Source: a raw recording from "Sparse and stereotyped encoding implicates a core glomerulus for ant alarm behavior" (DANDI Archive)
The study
The authors image odour-evoked calcium signals in the antennal lobe, the brain's first smell centre, of living clonal raider ants (Ooceraea biroi). They ask how alarm pheromones are represented across glomeruli and how alike this is between individuals.

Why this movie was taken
It is one of many recordings, in the unilateral alarm pheromone set, made to compare alarm pheromones, general odorants and a paraffin oil control across ants. Nobody chose it for what it shows. The female worker (98-104 days into adulthood; ie1-DsRed, ObirOrco-QF2, 15xQUAS-GCaMP6s) expresses GCaMP6s in olfactory sensory neurons; their axon endings brighten as calcium rises. 4-methyl-3-heptanol (0.75%) was given from 2.3 to 7.3 s. Right antennal lobe by two-photon; up is lateral, right is anterior, though the picture may be rotated or mirrored. Left: fluorescence, dim planes brightened. Right: largest rise over the first two volumes, black 0% or less to white +150%; falls are not shown. Maximum projection of 8 of 33 planes (35-140 µm deep), so depth is lost. 40 volumes, about 1.2 s apart, 0-47.18 s; 0.385 µm per pixel. Sideways shifts were corrected per plane; tissue movement or depth drift can still cause speckle, patches or bright edges at right.

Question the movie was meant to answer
Does fluorescence in the antennal lobe change around the odour, and if so where, when and for how long?

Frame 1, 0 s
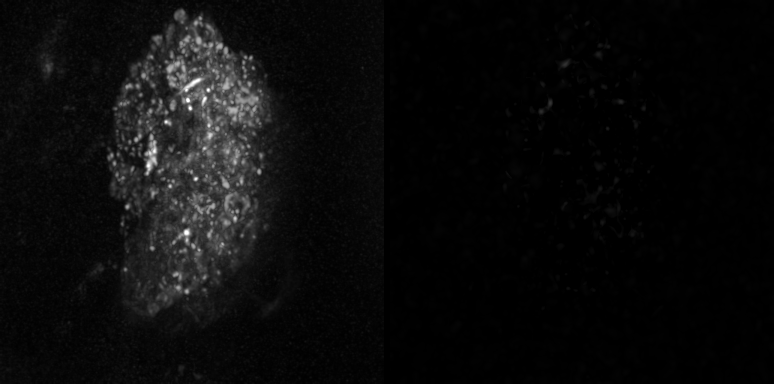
The antennal lobe of this adult worker is at rest, before any odour arrives. Its olfactory sensory neurons have their cell bodies in the antenna, where odorant receptors paired with the co-receptor Orco open cation channels when a ligand binds. Their axons run into the brain and end in glomeruli, of which this species has roughly 500. In insects generally, neurons sharing a receptor converge on the same glomerulus, where they synapse onto projection neurons and local interneurons, so an odour becomes a spatial pattern of active glomeruli. Here the Orco-driven GCaMP6s reports calcium in the sensory axon endings only, the input side of each synapse.

At baseline, GCaMP6s already outlines the whole lobe as densely packed endings, with small bright varicosities and a few ring-like profiles that are probably glomerular rims. The brightest spots and short streaks may be axon bundles or indicator-rich endings; resting brightness alone does not show activity. The rise map holds only faint, scattered flecks, as expected because this volume helps define the baseline.

At 2.3 s the ant receives 4-methyl-3-heptanol, an alarm pheromone. The test is whether calcium rises in a few glomeruli or many, and how long it lasts.

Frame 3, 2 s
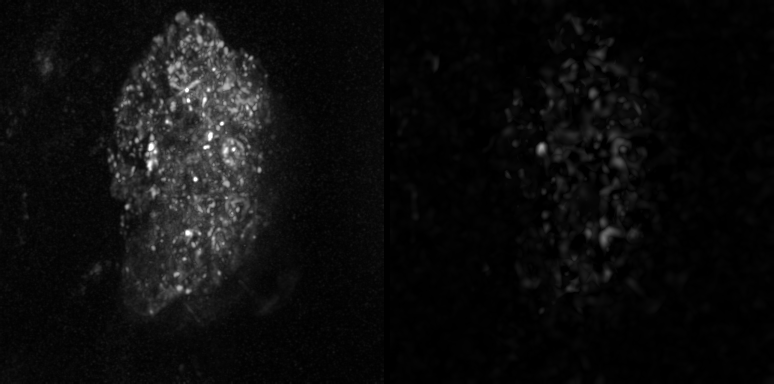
The lobe has probably shifted slightly in depth just as the odour starts, and no clear glomerular calcium response stands out yet. Between 1 and 2 s its resting anatomy changes: the bright streak in the upper lobe dims by about a quarter but stays visible, new bright spots appear in the middle, and ring-like profiles along one side sharpen. Calcium entry should brighten the same endings in place; different structures coming and going together suggests that the sampled planes now cut other tissue.

The rise map agrees, with weak patches, partial rings and crescents scattered across the lobe. It also rises partly because this is the first volume outside the baseline. The strongest spot, near the bright cluster at one edge, and a crescent lower down could be early responses, but this volume falls at about odour onset, leaving little time for transduction and slow GCaMP6s to build a signal. Muscle contraction or haemolymph pumping may have moved the brain; whether the odour delivery triggered it cannot be told. A real response should persist in whole, glomerulus-sized patches.

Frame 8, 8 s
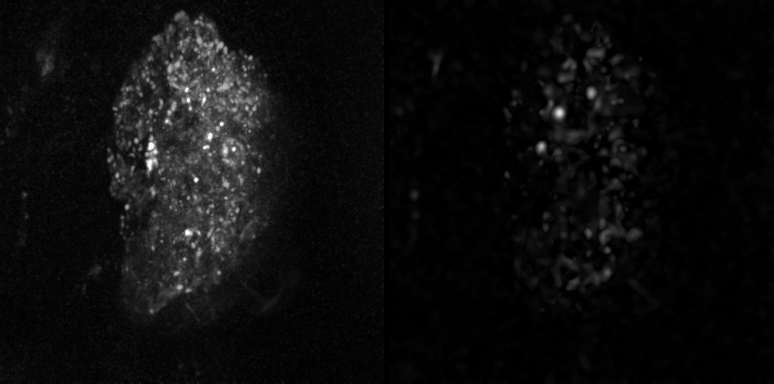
During most of the 4-methyl-3-heptanol pulse, the sensory endings show no broad rise in calcium and no rise filling a glomerulus. One tiny site then brightens abruptly in the upper lobe: it starts at about 7 s, as the pulse ends at 7.3 s, and is the strongest in the lobe at 8 s. It is a single bead about 2 µm wide, probably one axon varicosity; the endings around it and its bead-like neighbours hold their brightness and position. That steadiness favours calcium over a local shift. Yet sensory axons that share a receptor fill a glomerulus together, so one bead is a weak sign of an odour response. The timing itself is plausible: in another trial of this ant, a whole glomerulus also began to answer 6-methyl-5-hepten-2-one at about 7 s.

The edge spot and lower crescent, both present at odour onset, persist without steady growth, so persistence alone was too weak a test: a lasting depth shift would do the same. Another compact spot, near the new one, strengthens by about 4-5 s and stays, a weaker candidate. The ring-like profiles and a thin upper streak keep changing, so depth drift probably continues.

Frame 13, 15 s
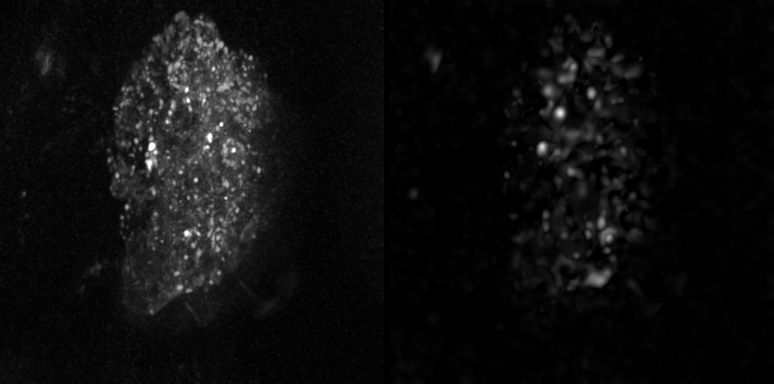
The small upper site rises and then fades as an ending would when loading and clearing calcium. It stays in place, peaks at about 10 s, 2-3 s after the odour ends, at 2.5 times its baseline or more, and by 15 s keeps about two thirds of that rise. Neither the steady spot at the lobe's edge nor the beads beside it share this time course, which argues against one shift of the whole lobe. The indicator alone does not explain so slow a fade: in mouse sensory neurons a single-spike GCaMP6s signal decays with a time constant of about 0.7 s [PMC5898788]. Calcium would have to keep entering or clear slowly, perhaps because vapour lingers. The site remains one bead without a surrounding glomerular rise, so spontaneous activity in one axon, or a swelling slowly crossing the sampled plane, fits as well as 4-methyl-3-heptanol.

From 12-13 s a softer patch grows beside this site, possibly a second late glomerulus. By 15 s, however, weak patches multiply across the lobe, the lower crescent fills toward a ring, and an irregular patch appears abruptly near the lower margin. Such scattered late change more likely reflects renewed depth drift than new odour recruitment.

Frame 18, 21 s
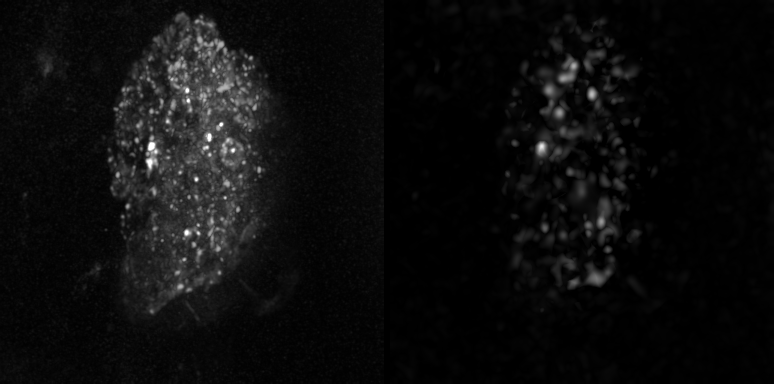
The small upper bead goes on losing its signal slowly, with no new odour-evoked wave elsewhere. About half its rise remains at 17 s, and from 18 to 21 s it holds near 40%, nearly 14 s after the odour ended. Incomplete calcium clearance or lingering 4-methyl-3-heptanol could leave such a remainder, but so could a lasting depth shift, as at the edge spot, which stays strong throughout.

The soft patch beside this site now looks less like a second late glomerulus. It and the patches above it dim together at 18 s and return together at 19 s, whereas independent sensory axons would rarely keep such step. A band across the middle of the lobe strengthens as they dim and has faded by 21 s, while a structure outside the lobe also comes and goes. Small brain movements explain this better than calcium. The lower ring breaks up after 15 s, but the patch near the lower margin persists, so part of the displacement probably remains.

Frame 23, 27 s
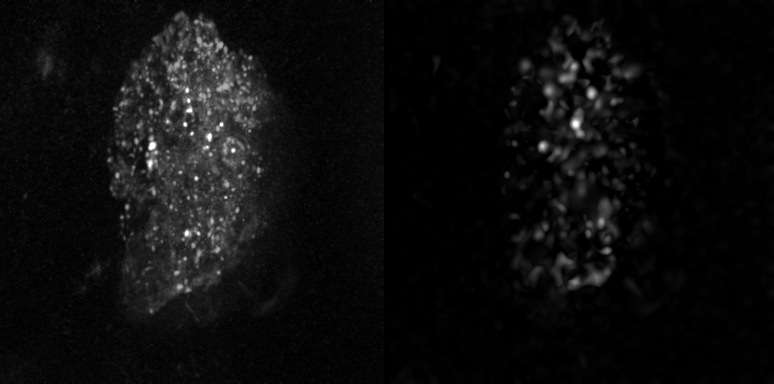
The lobe probably shifts again in depth between 21 and 22 s, and no sensory ending shows a convincing new response to 4-methyl-3-heptanol. The small upper bead keeps fading and by 25-27 s holds only about a tenth of its peak rise. A compact site in the upper-middle lobe, absent at 21 s, appears at 22 s, becomes the strongest rise by 23 s and holds to 27 s. Taken alone, that could be sustained spontaneous firing in one receptor type. But a row of bead-like varicosities comes into view beside it in the same volume, and a patch beside the persistent one at the lower margin strengthens. The ringed profile also changes its bright contents. This suggests that other axon segments have entered the sampled planes.

The band across mid-lobe returns, clearest at 24-25 s and weaker by 27 s, fitting repeated small movements. The new site starts almost 15 s after the odour ended, making direct receptor activation unlikely. The edge spot persists but weakens, so its brightness too probably tracks position more than calcium.

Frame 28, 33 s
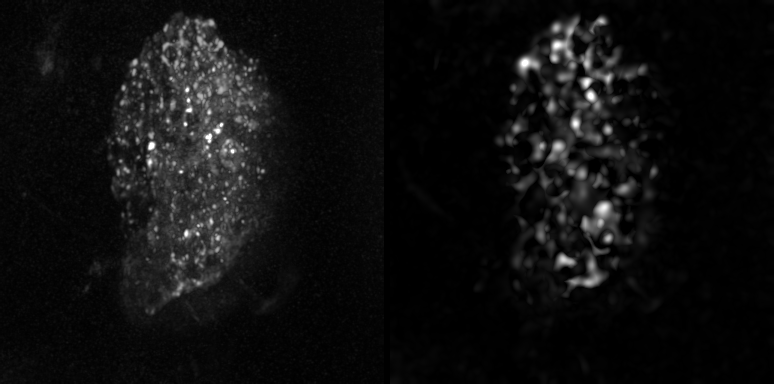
The lobe most likely moves again in depth after about three quiet seconds, so the widespread rise by 33 s is probably not a new wave of calcium in the sensory endings. From 27 to 29 s the pattern barely changes. At 31 s patches near the upper tip brighten abruptly, and at 33 s a spot on the upper margin and a larger patch in the lower-middle lobe join them. The resting anatomy changes too: a cluster of bright varicosities appears in mid-lobe, the bright edge streak shortens, and the tissue outside the lobe fades.

The edge spot dims as the patch beside it strengthens, which supports the view that it tracks position. The upper-middle site stays fairly steady, so local spontaneous firing there remains possible. With 4-methyl-3-heptanol gone for about 24 s, fresh receptor activation is unlikely. The lower-middle patch is glomerulus-sized, but it grows amid this displacement and cannot be trusted as activity.

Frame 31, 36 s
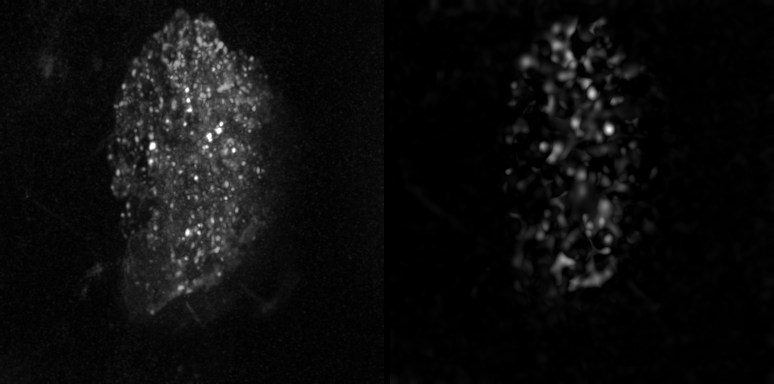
The lobe probably moves partway back toward its earlier depth, ending the widespread rise of the last few seconds. Two spots near the upper end, weaker at 33 s, join it at 34 s and stay at 35 s, but at 36 s both fall to less than half, while the upper-margin spot and the lower-middle patch dim sharply with them. GCaMP6s could lose this much signal in a volume, but sensory endings of many receptor types would have to clear calcium in step. The tissue probably moved instead: at 36 s some varicosities in mid-lobe change while the bright cluster stays, so the return is incomplete. This strengthens the doubt about the lower-middle patch.

One compact site within that cluster, which came into view with the 33 s shift, strengthens further at 34 s and remains strong at 36 s while its neighbours dim. Local spontaneous calcium could do this, but its start in the same volume as the displacement favours a bright axon segment that now lies in the sampled planes. With 4-methyl-3-heptanol off for almost 29 s, a direct odour response is unlikely.

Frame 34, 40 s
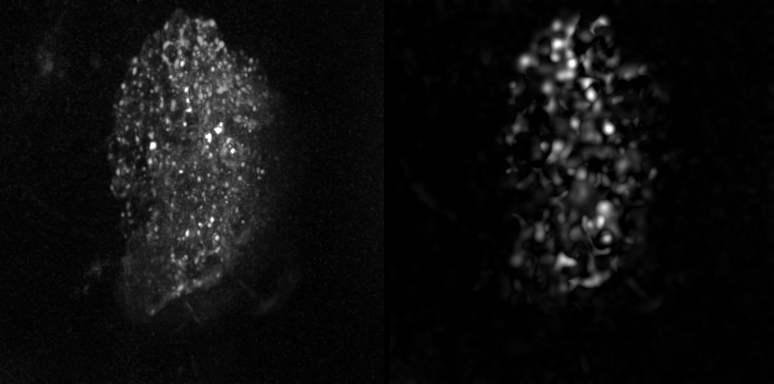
The lobe first settles back and then probably moves again toward the depth it held at 33-34 s, and the sensory endings show no new wave of calcium. After 36 s the rises across the upper lobe weaken further, and they recover only slightly by 39 s; at 38-39 s the anatomy again closely resembles that of 24-29 s. At 40 s the patches near the upper tip, the upper-margin spot and the lower-middle patch all strengthen within one volume, much the same group that rose at 33 s. The anatomy repeats too: the bright edge streak shortens again, the tissue outside the lobe fades, and ring-like profiles, probably glomerular rims, sharpen near the upper tip. Synchronous spontaneous firing could light the same glomeruli twice, but it would not change the tissue outside the lobe.

The lower-middle patch follows this displacement both ways, so it is poor evidence of activity. The compact site in the varicosity cluster stays strong in the rise map throughout, so sustained local calcium or a well-sampled axon segment both remain possible. About 33 s after 4-methyl-3-heptanol ended, neither needs the odour.

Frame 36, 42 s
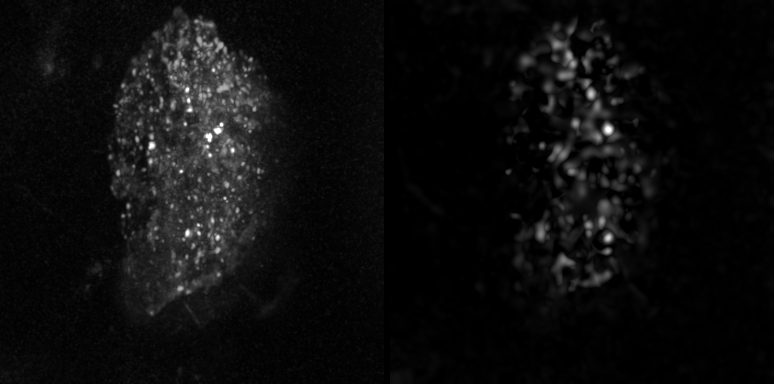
The lobe probably moves back toward its 36 s depth, so the second widespread rise ends without the sensory endings having to clear calcium. The rise holds through 41 s, even strengthening near the upper tip. By 42 s the tip patches, the upper-margin spot and the lower-middle patch all dim sharply together. GCaMP6s may be able to follow such a fall, but endings of many receptor types would be unlikely to recover in step. The anatomy changes at the same moment: the ring-like profiles near the tip blur and many small varicosities are exchanged, as expected if other tissue enters the sampled planes.

The compact site in the varicosity cluster weakens slightly at 41 s and is strong again at 42 s, and the neighbouring varicosities also look smaller and then larger. This modestly favours a bright axon segment moving through the sampled planes over sustained local calcium. Nothing here suggests a new response to 4-methyl-3-heptanol, which ended almost 35 s ago.

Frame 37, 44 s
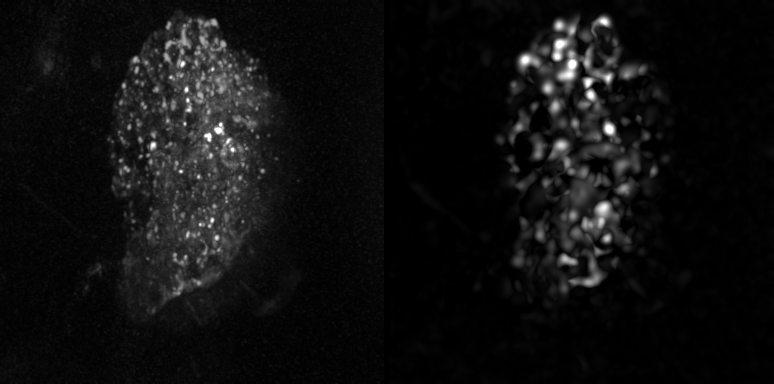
The lobe probably shifts a third time, and further than before: its anatomy by 44 s only partly matches that of 33-34 or 40 s and is the least like the start of the recording so far. The renewed widespread rise is therefore unlikely to be the sensory endings taking up calcium together. The tip patches, upper-margin spot and lower-middle patch, dim at 42 s, are all strong again by 44 s. The resting anatomy changes with them: ring-like profiles, probably glomerular rims, sharpen near the tip, while bright varicosities in the lower lobe shrink and dim. Calcium entry could brighten endings, but would not exchange one set of structures for another. The repeated to-and-fro suggests intermittent muscle contraction or haemolymph pumping, though neither is visible here.

The compact site in the varicosity cluster stays strong and in place through this shift, so sustained local calcium remains possible; but the cluster itself grows as the tissue moves, so an axon segment that is now better sampled fits as well. About 36 s after 4-methyl-3-heptanol ended, an odour response is improbable.

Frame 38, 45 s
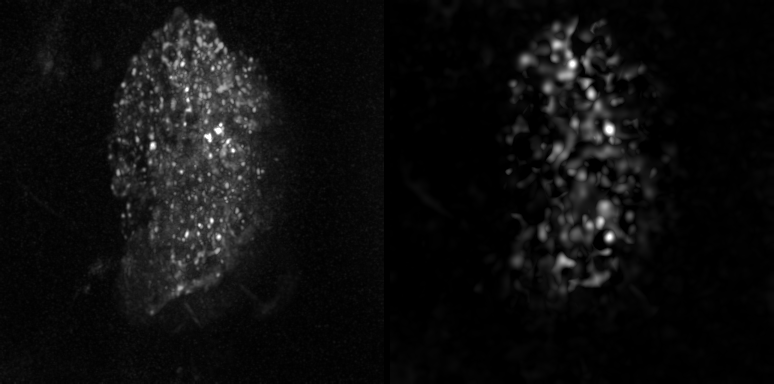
The lobe probably swings back for a third time toward its 42 s depth, so the widespread rise falls without the sensory endings needing to clear calcium together. Most tip patches, the upper-margin spot and the lower-middle patch dim within one volume, more in step than endings of many receptor types should. The ring-like profiles near the tip blur as the lobe moves. A lower-lobe varicosity that had dimmed at 44 s is bright again, and the rise at its position, weaker then, becomes one of the strongest in the lobe. That rise is best read as an axon swelling moving back into the sampled planes, and it shows how displacement alone can imitate a local response.

The compact site in the varicosity cluster again barely changes, as does one spot near the tip. Sustained local calcium would fit, but so would endings that extend far enough in depth to stay sampled. Nothing links either site to 4-methyl-3-heptanol, which ended about 38 s ago.

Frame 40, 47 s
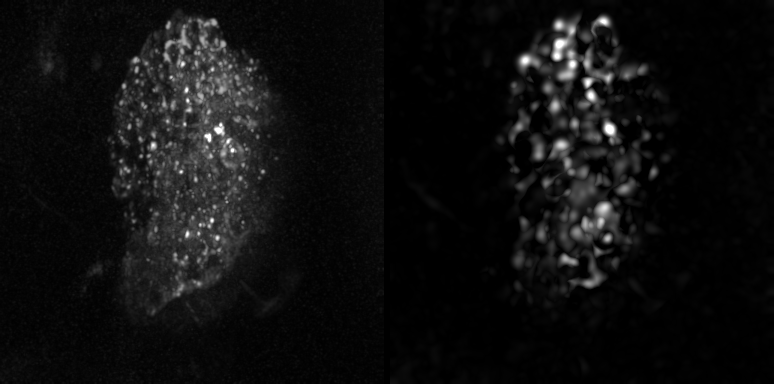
The lobe probably shifts a fourth time, in two steps: at 46 s its anatomy resembles that of 40 s and at 47 s the more distant position of 44 s. This last widespread rise is therefore unlikely to be calcium entering many sensory endings together. The tip patches, upper-margin spot and lower-middle patch strengthen at 46 s and mostly hold or grow by 47 s. Meanwhile the lower-lobe varicosity's rise fades stepwise, the bright edge streak shrinks and ring-like profiles sharpen near the tip. These opposite changes fit tissue passing through the sampled planes.

The compact site in the varicosity cluster stays strong, so sustained local calcium remains possible there, but it began long after the odour and together with a shift. Across the recording, the only plausible response to 4-methyl-3-heptanol is the small upper bead that rose from about 7-8 s, peaked at about 10 s and faded over some 20 s. It is a single varicosity with no glomerulus around it, so one trial with this much movement cannot tie it to the odour, or rule out weaker responses elsewhere.

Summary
Olfactory sensory neurons carry odour information from the antenna to the antennal lobe, where GCaMP6s reports calcium in their axon endings, the input to each glomerulus. In this worker the endings outlined the lobe at rest (0 s). During 4-methyl-3-heptanol (2.3-7.3 s) they showed no broad calcium rise and none that filled a glomerulus, and the tissue probably shifted in depth near odour onset. One bead about 2 µm wide in the upper lobe, probably a single varicosity, began to brighten at about 7-8 s, peaked at about 10 s, kept about half its rise at 17 s and was back at baseline by about 31 s, while its neighbours stayed unchanged. This resembles calcium loading and slow clearance in one axon, but its link to the odour is uncertain. Further depth shifts followed, at 22 s and from 31 s on. The lobe then moved to and fro: widespread rises at 33, 40, 44 and 46-47 s fell back at 36, 42 and 45 s. Resting anatomy changed in step, so displacement explains these rises better than calcium entering many endings together.

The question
The movie answers this only partly. Fluorescence does change around the odour, but most changes cannot be read as calcium. The best candidate is the small upper bead: about 7-8 s to 31 s, with a peak at about 10 s. Its timing is not unusual for this ant: in another trial a glomerulus began to answer 6-methyl-5-hepten-2-one at about 7 s. That response, however, filled a patch 7-8 µm wide and lasted, whereas here one bead changed alone, and a second 4-methyl-3-heptanol trial of this ant shows no clear match, although its depth differs. A response is possible but unproven. Sparse activation would be expected: in related work only a few of the roughly 500 glomeruli answer alarm pheromones [PMC11265976]. Patches at 2 s come too early and with shifting anatomy. The late widespread rises are probably movement. Weak responses, or responses in the 25 planes not shown, cannot be excluded.

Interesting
1. The lobe moves through a few recurring positions: one seen at 24-29 and 38-39 s, one near 33-35 and 40-41 s, and a more distant one at 44 and 47 s, with shorter intervals late on. Muscle contraction or haemolymph pumping could drive this, perhaps altered by arousal. I am fairly sure of movement, but not of its cause or any link to the odour. Filming the body and comparing pheromone with paraffin oil trials would test both.

2. The small upper bead rises around odour offset and fades over some 20 s, much more slowly than GCaMP6s alone would impose. It could reflect calcium in one responding axon, spontaneous activity, or a swelling slowly crossing the sampled plane. My confidence in an odour response is low. Repeated trials, all 33 planes around the bead and a calcium-independent reference (DsRed, if visible there) would separate these.

3. A compact site among the mid-lobe varicosities appears with the 33 s shift and stays strong through every later one. It could be sustained spontaneous calcium, but an indicator-rich axon segment that stays sampled is likelier, because it arrived with the displacement. My confidence in activity is low. Full-depth recordings without odour, before and after silencing the antenna, would help.

